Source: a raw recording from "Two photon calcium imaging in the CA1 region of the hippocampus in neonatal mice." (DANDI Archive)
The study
The authors imaged hippocampal area CA1 with a two-photon microscope in unanaesthetised, head-fixed mouse pups 5 to 12 days old, usually recording spontaneous movements too. They ask how pyramidal cell and interneuron activity relates to the pup's movements, and whether that changes with age.

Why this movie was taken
It is one of many spontaneous-activity recordings, not chosen for what it shows. GAD-Cre pup, postnatal day 5, lower pyramidal layer. One grey panel: virally expressed GCaMP6s in both cell types, brighter when calcium rises; the tdTomato channel marking interneurons is not shown. No stimulus. Excerpt of 59.36 s, 168 frames about 0.36 s apart, each averaging 3 raw frames, so brief events are blurred. Nominally 1 µm per displayed pixel, 2x enlarged, edges trimmed, lightly smoothed, fixed contrast. The authors motion-corrected it, but movement can shift the focal plane. Annotated: REM sleep 0-23.7 and 39.7-59.4 s; awake 23.7-31.7 and 35.7-39.7 s; wake-sleep transition 31.7-35.7 s; startles 23.4, 35.3 s; complex movements 24.8-26.3 s; limb or tail twitches near 7.6-7.8, 18.7-19.2, 24.0, 35.7-36.0, 46.4, 50.5-51.4, 53.9 s.

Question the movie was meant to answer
Which spots change brightness, when, and does this bear any relation in time to the annotated movements or sleep-wake states?

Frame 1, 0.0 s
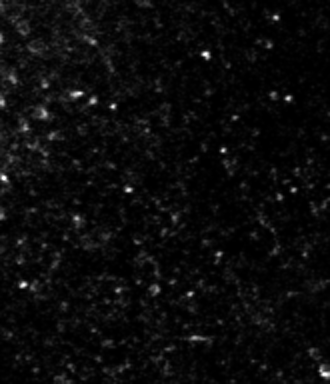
This is CA1 of a five-day-old mouse, in the lower pyramidal layer, where densely packed immature pyramidal cells mingle with scattered GABAergic interneurons. Spikes open voltage-gated calcium channels, and GCaMP6s reports the calcium that enters. Its slow decay outlasts the spikes, so brief bursts should appear as brightening over several frames. Both cell types express it, so brightness alone cannot tell them apart.

In other work at this age, CA1 activity comes in intermittent synchronous bursts, often following twitches and startles, whose sensory feedback reaches the hippocampus through the entorhinal cortex. GABAergic synapses onto pyramidal cells are still maturing, so perisomatic inhibition is probably weak. The recording tests whether cells fire with movements or with sleep-wake state.

The pup is annotated as in REM sleep, with no movement marked until about 7.6 s. Most of the network looks quiet: somata are barely above background, and only scattered cells or processes are bright. Several in the close-up form crescents around a darker centre, as expected when GCaMP is kept out of the nucleus. Thin curved or straight segments are probably neurites. One frame cannot separate active cells from strong expressers with high resting fluorescence; only changes over time will.

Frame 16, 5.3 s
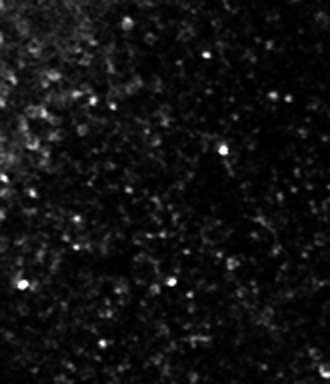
The network moves from isolated firing to a shared burst of activity while the pup is in REM sleep, with no movement annotated. At about 2.8 s one soma in the dense cell cluster fills with calcium around its dark nucleus, then fades by 4.3 s, as a short spike burst in a single cell would. A few distant cells begin to rise around 4.3 s. By 5.3 s many are brighter together: ring-shaped somata in the cluster, the haze between them, and compact spots far across the layer.

The haze is probably neuropil, suggesting that axons and dendrites share the event. Several steadily bright spots hardly change or move, so a focal shift is an unlikely explanation. Common input from CA3 or entorhinal cortex could recruit such scattered cells. Because this precedes the first marked twitch by over 2 s, that twitch cannot be its trigger; an internal burst, or feedback from an undetected movement, remains possible.

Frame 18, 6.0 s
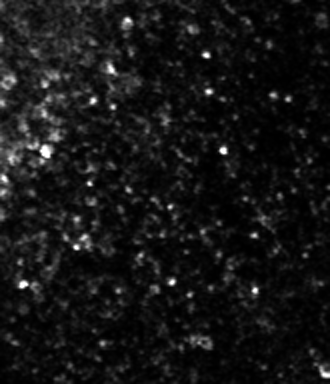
The burst is still growing, and it grows mainly by adding cells: nearly all the structures active at 5.3 s are still bright at 6.0 s, while many new ones have joined them. Recruitment is thus staggered over at least 0.7 s rather than being a single synchronous volley. One soma in the dense cluster jumps from near background to the brightest cell there by 5.7 s and stays bright at 6.0 s. That fast rise and slow fall fits a strong spike burst reported by GCaMP6s. By 6.0 s an elongated cell at the cluster's margin and a ring-shaped soma at its far edge have also brightened, along with a ring-shaped cell and a few compact spots farther across the layer, and the neuropil haze on the dense side has thickened.

Only a few spots bright at 5.3 s have faded, some within one frame. That is quick for GCaMP6s, so thin neurites or slight axial movement may contribute, although other reference spots hold steady. Staggered firing could reflect sparse recurrent or CA3 drive reaching cells at different times. No movement is marked yet, which still favours internally generated activity.

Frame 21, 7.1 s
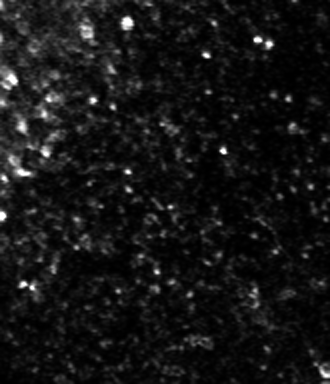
The burst reaches a plateau and keeps passing from cell to cell: between 6.0 and 7.1 s about as many structures fade as brighten, so the number active barely changes. Counting the first cells to rise near 4.3 s, recruitment now spans nearly 3 s, still with no movement marked. The cluster soma that peaked near 6.0 s dims gradually through 7.1 s, as calcium is cleared and GCaMP6s slowly releases it. Others take over: the ring-shaped soma at the cluster's far edge jumps by 6.4 s and stays bright, a nearby soma peaks around 6.4-6.8 s, and a flattened profile beside it lights up at 6.8 s. A ring-shaped soma outside the cluster rises through 6.8 and 7.1 s.

Two adjacent compact spots far across the layer brighten abruptly at 7.1 s. They could be neighbouring small cells or parts of one neurite. Meanwhile several distant spots and the elongated cell at the cluster's margin have faded.

This turnover fits prolonged, uneven excitatory drive better than one shared volley, although its source is not visible. The twitch marked near 7.6 s will show whether movement adds to this ongoing activity.

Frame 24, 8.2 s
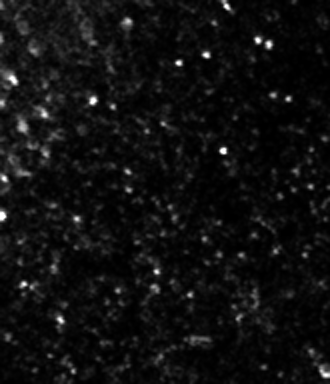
The shared burst is winding down: recruitment no longer keeps pace with calcium clearance. The flattened profile, the ring-shaped soma beside it and their neighbours in the dense cluster dim steadily from 7.1 to 8.2 s, and the haze between them thins. The ring-shaped soma outside the cluster and the round bright cell near it also fade. This gradual decline fits cells that have largely stopped firing while pumps remove calcium and GCaMP6s releases it. Receding excitatory drive, adaptation or synaptic depression could each end the burst.

The twitch at about 7.6-7.8 s falls within this decline and neither restarts the burst nor visibly changes its course. A few sparse structures do brighten: a short elongated profile and a distant compact spot from 7.8 s, and another spot abruptly at 8.2 s. They could be twitch responses, unrelated firing or structures shifted into focus by the movement. Because feedback and GCaMP6s both add delay, a later network response remains possible.

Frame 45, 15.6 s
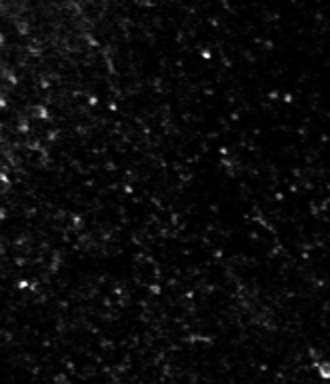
CA1 falls back to quiet and stays there, with no new shared burst. Most somata in the dense cluster, and the haze between them, fade mainly by 9.2-10.7 s, then settle near a low baseline as the remaining calcium is cleared. Compact spots across the layer decay at different rates: the adjacent pair is much dimmer by 9.2 s, while another bright spot declines until about 12 s. Different calcium loads, buffering or a few late spikes could explain the spread.

One compact spot fires alone during this silence: it jumps within one frame at 13.5 s, then decays over about 2-3 s, as GCaMP6s does after a brief spike burst, and its neighbours do not follow. A crescent-shaped cluster soma and several other spots persist with little change, so they probably have high resting fluorescence; their stable positions and brightness argue against focus loss.

No delayed network response to the 7.6-7.8 s twitch appears. The pup remains in REM sleep throughout, so this sleep state alone does not sustain the burst. Intermittent excitatory drive separated by network silence fits better.

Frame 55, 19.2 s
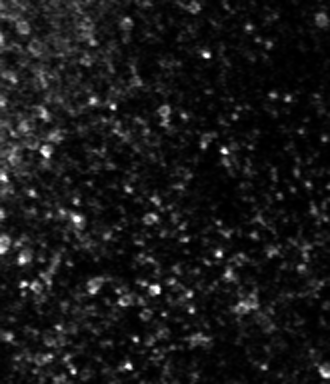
CA1 enters a second shared burst, still in REM sleep, in two steps: a modest rise about 1 s before the twitch marked at 18.7-19.2 s, then a much larger one just after that twitch begins. The first cells stir by 17.4 s. By 17.8 s a compact structure flashes and faint ring-shaped somata and the haze brighten; by 18.1-18.5 s one soma lights up beside a persistent bright spot and a group of cells farther across the layer joins. The rise then levels off at 18.8 s, as the compact structure fades.

Between 18.8 and 19.2 s the number of active structures nearly triples: many more ring-shaped somata and the haze around them brighten. The twitch cannot have caused the first step unless movement began well before it was marked. The second step starts within about half a second of the 18.7 s hindlimb and tail twitches, as sensory feedback would: in anaesthetised rat pups of this age, limb or whisker-pad stimulation evokes hippocampal sharp waves after about 0.2 s [PMC10217913]. Internal drive may thus have begun the burst and feedback amplified it, or one upstream event may have driven both.

Reference spots hold position and brightness, so a focal shift does not explain either step.

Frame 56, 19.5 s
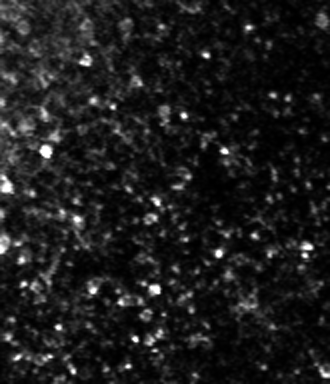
The second burst comes close to its peak just after the marked twitch ends, and it grows by adding cells to those already active: most structures bright at 19.2 s stay bright, and many more brighten than dim. This is the largest recruitment so far, well above the first burst. One soma, already partly bright at 19.2 s, fills with signal across its whole profile within one frame. Such a steep rise fits a strong spike burst, though display saturation may hide a dimmer nucleus. A soma at the field edge enlarges in the same way, another appears almost from background, and a compact pair far across the layer jumps together. The haze thickens too, so axons and dendrites probably share the event.

A few somata bright at 19.2 s dim, so their firing has probably already slackened. Reference spots hold position and brightness, so a focal shift is unlikely to explain the main rises.

These rises come at the right time for sensory feedback from the twitches at 18.7 and 19.2 s, unlike the burst's earliest step. The first burst grew without any movement marked, however, so continuing internal drive remains possible.

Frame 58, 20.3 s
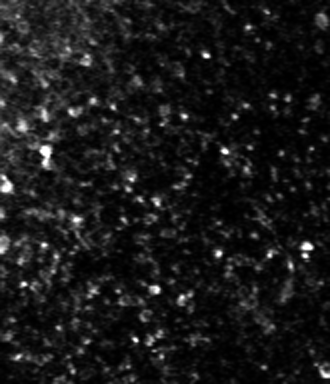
The second burst is starting to wind down: firing is becoming sparser, although a few cells still join about 0.5-1 s after the marked twitch ends. Many somata and the haze around them are dimmer by 20.3 s, as expected when fewer cells fire and calcium is cleared. The filled soma stays bright, while a structure touching it lights up abruptly at 20.3 s. Calcium entry with a backpropagating spike would take milliseconds, so this delay favours a separate neighbouring cell over the first soma's dendrite, unless the dendrite had its own late calcium event.

Another soma brightens at 19.9 s and persists. Far across the layer, an elongated profile and a thin process leading toward it become clear at 20.3 s. They may belong to one active neuron, but slight axial movement could also reveal them, even though many reference spots hold position. These late rises could still be delayed twitch feedback, yet the first burst had a similar uneven tail without a marked movement.

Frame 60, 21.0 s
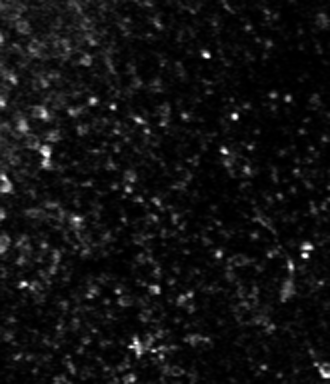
The second burst is now clearly ending: most cells have stopped adding calcium faster than they remove it, about 1-2 s after the marked twitch. Ring-shaped somata and the neuropil haze dim progressively through 20.6 and 21.0 s. The filled soma and the structure touching it fade together. As a bright soma at the field edge dims, a darker centre emerges, which suggests its earlier filled look was partly display saturation hiding a GCaMP-poor nucleus.

A few structures go against the trend. A small branched structure appears by 20.6 s where there had been a compact spot, and persists at 21.0 s; it could be a neurite branch point with local calcium entry, or a process shifted into focus. A separate compact spot brightens at 21.0 s. The elongated profile and its thin process stay visible and brighten slightly, which supports their belonging to one neuron, probably still firing. Such sparse late activity resembles the first burst's tail, so it need not be twitch feedback.

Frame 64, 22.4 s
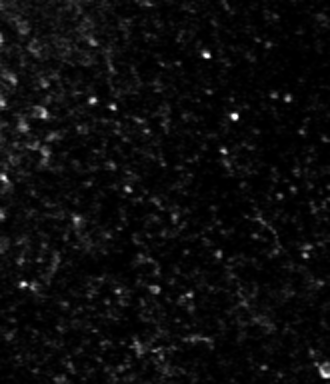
CA1 is clearing the calcium left by the second burst and returning toward quiet, still in REM sleep and with no movement marked. The filled soma and the structure touching it dim steadily from 21.0 to 22.4 s, the adjacent compact pair also fades, and the neuropil haze thins. This graded decline fits cells that have mostly stopped firing. In the soma at the field edge, the body fades while a small bright spot on its margin persists, perhaps a separate process or a GCaMP-rich patch.

One compact spot across the layer brightens by 21.3 s and stays bright until 22.4 s, so isolated activity continues without recruiting neighbours.

The elongated profile and the bright bead on its process fade together and are almost gone by 22.4 s, as expected of two compartments of one neuron clearing calcium after a shared event. The thin curved neurite they line up with remains, but it has been visible since long before this burst, so its persistence does not argue against one cell; only continuous tracing in depth could prove the connection.

The layer is therefore fairly quiet about 1 s before the marked startle.

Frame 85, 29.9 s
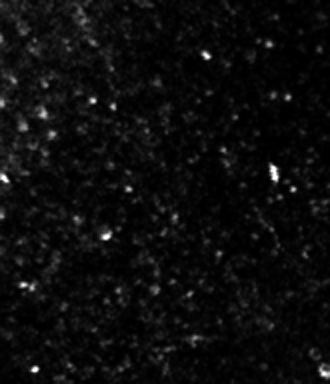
After the startle and awakening, CA1 gives a weak, brief rise across the layer and then sparse, strong activity in a few cells, not a full burst. At 23.5 s the layer is still quiet. By 24.2 s, about 0.8 s after the startle and just after the 24.0 s forelimb twitches, faint somata and the haze on the denser side brighten together, by roughly a sixth of the earlier two bursts. In that frame a soma beside the corner crescent jumps to saturation, and by 24.5 s an elongated cell far across the layer is rising. All this precedes the complex movements.

During those movements, from 24.9 to 25.9 s, steady reference spots lose up to 45% of their brightness and the haze falls below baseline, so the focal plane shifted; it is nearly restored by 26.7 s. A network response there could be missed, and the corner soma's fall to a faint ring mixes decay with defocus.

The elongated cell stays bright through 29.9 s, long after focus returns, which suggests repeated firing. A structure at the opposite edge is bright from 25.2 s, a compact spot with a hazy neighbour by 26.3 s, and a soma climbs slowly to 29.9 s. Twitch feedback or arousal could drive these cells, perhaps interneurons, though their type is unknown. In week-old rats, feedback from waking movements is gated in the brainstem whereas twitch feedback is not [PMC4995095], which would suit a weak response.

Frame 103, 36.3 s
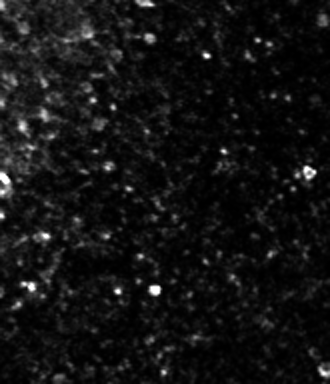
CA1 goes from near-silence to a third shared burst, and this one follows movement. While the pup is awake and entering the wake-sleep transition, the few active cells drop out: the elongated cell fades by 32.0 s and the crescent-shaped soma dims steadily to 35.2 s. One compact spot jumps at 32.0 s and decays slowly without recruiting neighbours.

The network is still quiet at 35.5 s, the first frame after the startle's onset. In the next frame, at 35.9 s, about 0.6 s after the startle and 0.2 s after the 35.7 s forelimb twitch, about two thirds of the eventual number of structures are already active: many ring-shaped or filled somata brighten across the layer and the haze rises on its denser side. More join by 36.3 s. Reference spots keep nearly all their brightness, so focus alone cannot explain this, although a thin curved neurite is lost around the startle.

The timing fits sensory feedback exciting CA1, but startle and twitch cannot be separated, and a shared upstream event remains possible. The earlier startle and twitch were followed by only a weak, brief rise, so movement recruits the network to very different degrees.

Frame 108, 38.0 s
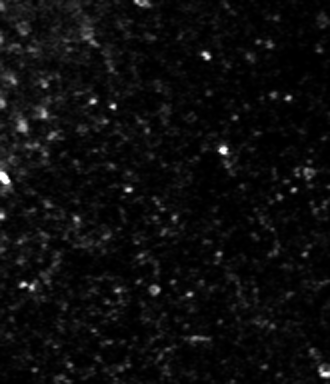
The third burst ends quickly: recruitment is largely over within about 0.6 s of the twitch's end, and CA1 clears calcium while the pup is awake with no movement marked. A ring-shaped soma in the dense cluster and a soma nearer the field's middle join at 36.6 s, as a forked, tapering profile brightens, perhaps a pyramidal cell body and dendrite. All three then fade. The haze thins, and two very bright somata farther across the layer dim, each revealing a darker centre by 38.0 s, as expected when firing stops and GCaMP6s decays.

Recruitment spanned at most about 1.4 s, shorter than in the earlier two bursts. That fits a brief sensory volley after the startle or twitch, though one burst cannot establish it.

One compact spot breaks the trend, brightening from 37.3 s and staying bright at 38.0 s. Its neighbours do not follow, so it is probably independent activity. Other reference spots stay steady, making a focal shift less likely.

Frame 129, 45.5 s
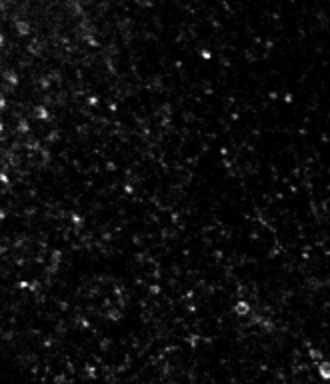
CA1 returns to quiet for several seconds as the pup passes from wakefulness back into REM sleep at 39.7 s, so entering REM does not itself trigger a burst. Cells clear calcium at different rates: the bright structure beside the dense cluster shrinks mainly by 41.9 s, while a rounded soma fades more gradually. The compact spot that brightened near 37.3 s also decays. Another spot flashes at 43.0 s and is gone by 44.1 s without recruiting neighbours, which fits isolated firing.

By 45.5 s a ring-shaped soma has risen from near background, alongside a few compact spots. This precedes the twitch marked near 46.4 s, so that twitch's feedback cannot explain it. It may be the start of another shared burst, but so few cells cannot show that yet.

The thin curved neurite lost around the startle is visible again by 39.1 s, which supports a temporary focal shift with movement. The fading straight segment, replaced by a branched form at 45.5 s, leaves slight later axial movement possible, though reference spots hold position.

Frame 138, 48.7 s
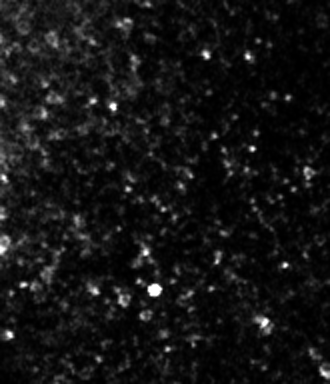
CA1 launches a fourth shared burst in REM sleep, after staying quiet through the 46.4 s twitch. The ring-shaped soma bright at 45.5 s fades by 46.9 s without recruiting others, so it was isolated firing rather than the possible burst onset I suggested.

At 47.6 s only a small structure near the later burst's brightest soma has begun to rise. By 48.3 s that soma jumps from a faint spot to saturation, an irregular profile beside the now-faded ring soma lights up, and the neuropil haze thickens on the denser side. By 48.7 s ring-shaped somata near the filled one, a soma at the field edge and compact spots across the layer have joined, again in staggered order.

Broad recruitment comes nearly 2 s after the twitch, later than after the 35 s movements. Direct sensory feedback is therefore a weaker explanation than internal CA3 or entorhinal drive, though slow reverberation remains possible. Reference spots and the thin curved neurite hold position, arguing against a focal shift.

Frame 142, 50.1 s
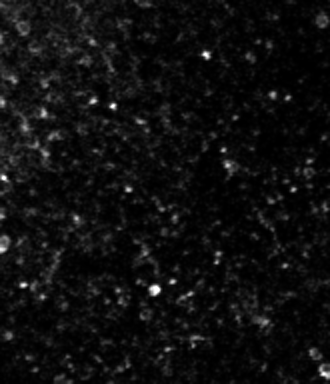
The fourth burst passes its peak and winds down before the twitch marked at about 50.5 s, so that movement cannot have shaped its rise or its main decline. Recruitment continues to 49.4 s: a compact spot beside the saturated soma, another near the dense cluster and one farther across the layer brighten by 49.1 s, and a ring-shaped soma at the far corner joins by 49.4 s and stays bright. Most onsets nonetheless fall within about 1 s, between 48.3 and 49.4 s, which is nearer to the quick recruitment after the 35 s movements than to the slow first burst. Rapid recruitment therefore does not need a movement just beforehand; internal drive can be nearly as abrupt.

From 49.7 s most participants clear calcium. The field-edge soma dims steadily, the irregular profile and several ring-shaped somata fade, and the haze thins. The saturated soma shrinks only slightly by 50.1 s, probably because its calcium load was large; the same soma was also among the brightest in the second and third bursts.

Near the cluster, a tapering profile loses its broad end while its thin process persists. Axial movement or overlapping cells could explain this, although reference spots hold position.

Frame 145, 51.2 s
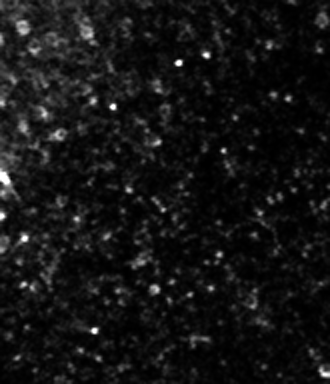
CA1 is recruited again before the fourth burst has fully cleared, and this time the rise coincides with the twitch marked at about 50.5-51.4 s. A compact spot switches on beside a persistent one at 50.5 s, while a ring-shaped soma on the denser side brightens modestly. At 50.8 s a cell at the field edge jumps to saturation, revealing a tapering process, probably a dendrite, that is clearer at 51.2 s. The wider rise comes only then: several ring-shaped somata light up and the neuropil haze thickens. The two bursts share members without being copies: the fourth burst's saturated soma keeps dimming and the edge cell, quiet in that burst, now dominates, yet about two fifths of the strong risers here had also risen in the fourth. A burst within the previous 3 s therefore does not exclude a cell from the next.

Broad recruitment about 0.7 s after twitch onset fits sensory feedback. The earliest rises are too close to onset to order, so a shared upstream event or renewed internal drive remains possible. Reference spots hold position, but the curved neurite sharpens and a nearby forked profile changes shape, so slight axial movement may contribute.

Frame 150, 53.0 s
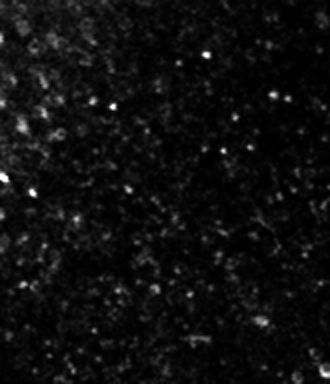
CA1 passes the peak of this fifth shared burst and begins clearing calcium, although some recruitment continues for nearly 1 s after the twitch ends. A soma on the denser side jumps from near background at 51.5 s, as the haze there peaks, then fades steadily. At 51.9 s an elongated profile and several compact spots far across the layer brighten. A slender profile and a spot near the saturated edge cell peak later, and a hazy patch across the layer rises by 52.6 s. By 53.0 s most ring-shaped somata and the haze have dimmed.

The edge cell stays bright while its tapering process fades, as expected if a thin dendrite, with more membrane per volume, clears calcium faster than its soma.

Most strong risers started within about 0.7 s, from 51.2 to 51.9 s, as tightly as after the 35 s movements, with a few stragglers around them. That compact onset, soon after the first twitches, suits a sensory volley, but the fourth burst was almost as quick with no such recent movement, so it does not prove one. Reference spots and the curved neurite persist, making a lasting focal shift unlikely.

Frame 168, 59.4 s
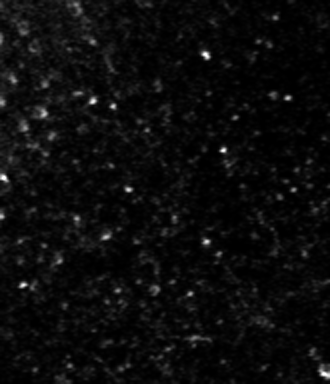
CA1 settles back into near-quiet for the rest of the REM episode. By 54.0 s most somata and the haze have dimmed as calcium is cleared, and one very bright compact spot has dropped out. By 54.4 s, about half a second after the 53.9 s twitch, the haze on the denser side and a few somata rise slightly, by about a tenth of a typical burst, then fade by 55.8 s. Two cluster somata rebrighten, and one cell beyond the cluster flashes by 55.1 s and is nearly gone by 57.2 s. Twitch feedback could drive this small response, but no full burst follows.

Later events are isolated: a persistent compact spot, the same one that fired alone at 32.0 s, brightens by 56.9 s and then decays, and another appears only at 59.4 s. A crescent-shaped soma at the field corner stays bright, suggesting repeated firing or high resting fluorescence. Reference spots hold position.

Across this minute, movement is neither necessary nor sufficient for a full burst: bursts one and four arose without a movement just before them, and several movements brought only a weak rise or none. Yet the sharpest recruitment often came within a second of a movement. Internal drive that sensory feedback sometimes triggers or enlarges fits best, though one recording cannot establish it.

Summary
CA1 at this age alternates between quiet and intermittent shared bursts: excitatory drive makes scattered cells spike, calcium enters, and GCaMP6s brightens and then fades as calcium is cleared. The layer produced five bursts in a minute. The first ran from about 4.3 to 8.2 s in REM sleep. The second, the largest, began at 17.4-17.8 s with a modest rise, jumped between 18.8 and 19.2 s just after a twitch began, and faded by 22.4 s. After the 23.4 s startle and awakening came only a weak, brief layer-wide rise at 24.2 s, then strong activity in a few cells to about 31 s. A third burst began at 35.9 s, after a startle and twitch. Back in REM sleep, the fourth began at 48.0 s and the fifth at 50.8-51.2 s, before the fourth had cleared. Most onsets spread over about 2 s in the first two bursts but 0.7-1.1 s in the last three. Steady reference spots kept their brightness to within about 10% through all five bursts, so focus does not explain them. This fits CA3 or entorhinal drive, sometimes triggered or enlarged by sensory feedback; neither input was visible.

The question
Partly answered. Ring-shaped somata, compact spots and haze that is probably neuropil brightened together, above half-height at about 5.3-7.8, 19.2-20.6, 35.9-37.0, 48.7-49.8 and 51.2-52.6 s. Burst three started within 0.6 s of a startle and 0.2 s of a twitch, burst five became broad about 0.7 s after twitch onset, and burst two began about 1 s before its twitch but nearly tripled its active structures within 0.5 s of it. Burst one preceded any marked movement, and burst four became broad about 2 s after one. The movements at 23.4-24.0 and 53.9 s drew rises of about 10-20% of a burst, and those at 7.6-7.8 and 46.4 s none. The layer also rose weakly near 1.1-1.4 s with no movement and at 45.1 s before one. Brightness rose after marked movements more than at most shuffled times, but this rests largely on the 18.7 s event and depends on the window chosen. In three other P5 recordings, one from this pup, brightness also rose after marked movements. In rat pups, such events follow about a third of somatosensory stimuli and also arise without movement [PMC10217913], which matches this mixture. Four bursts fell in REM sleep, but REM filled most of the excerpt, so no state preference is established. Cell types cannot be separated here.

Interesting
1. Bursts share members without repeating. One soma was among the brightest in bursts two, three and four, an edge cell in three and five, and about two fifths of burst five's strong risers had risen in burst four, only slightly above chance. Recent activity therefore did not exclude cells. I am moderately sure. In the second postnatal week, CA1 bursts recruit pyramidal cells almost randomly [PMC9762703]. Tracking identified somata over many bursts, against shuffles that preserve each cell's activity, would test it here.

2. Isolated firing did not spread: single compact spots jumped at 13.5, 32.0 and 56.9 s, the last two the same spot, with no shared burst following promptly. Single cells may be too weak to ignite the network, which would favour common input; some spots may be neurites. Confidence is moderate. Holographic stimulation of one or several cells, with CA3 or entorhinal silencing, would test this.

3. Awakening brought a weak shared rise and sustained activity in a few cells instead of a burst. An arousal-sensitive subset, perhaps interneurons, or brainstem gating of feedback from waking movements [PMC4995095] could explain it. Confidence is low, from one episode. During the complex movements, reference spots lost up to 45% of their brightness (24.9-25.9 s), so a focal shift may hide a response there. The tdTomato channel, repeated awakenings and volumetric imaging would test it.

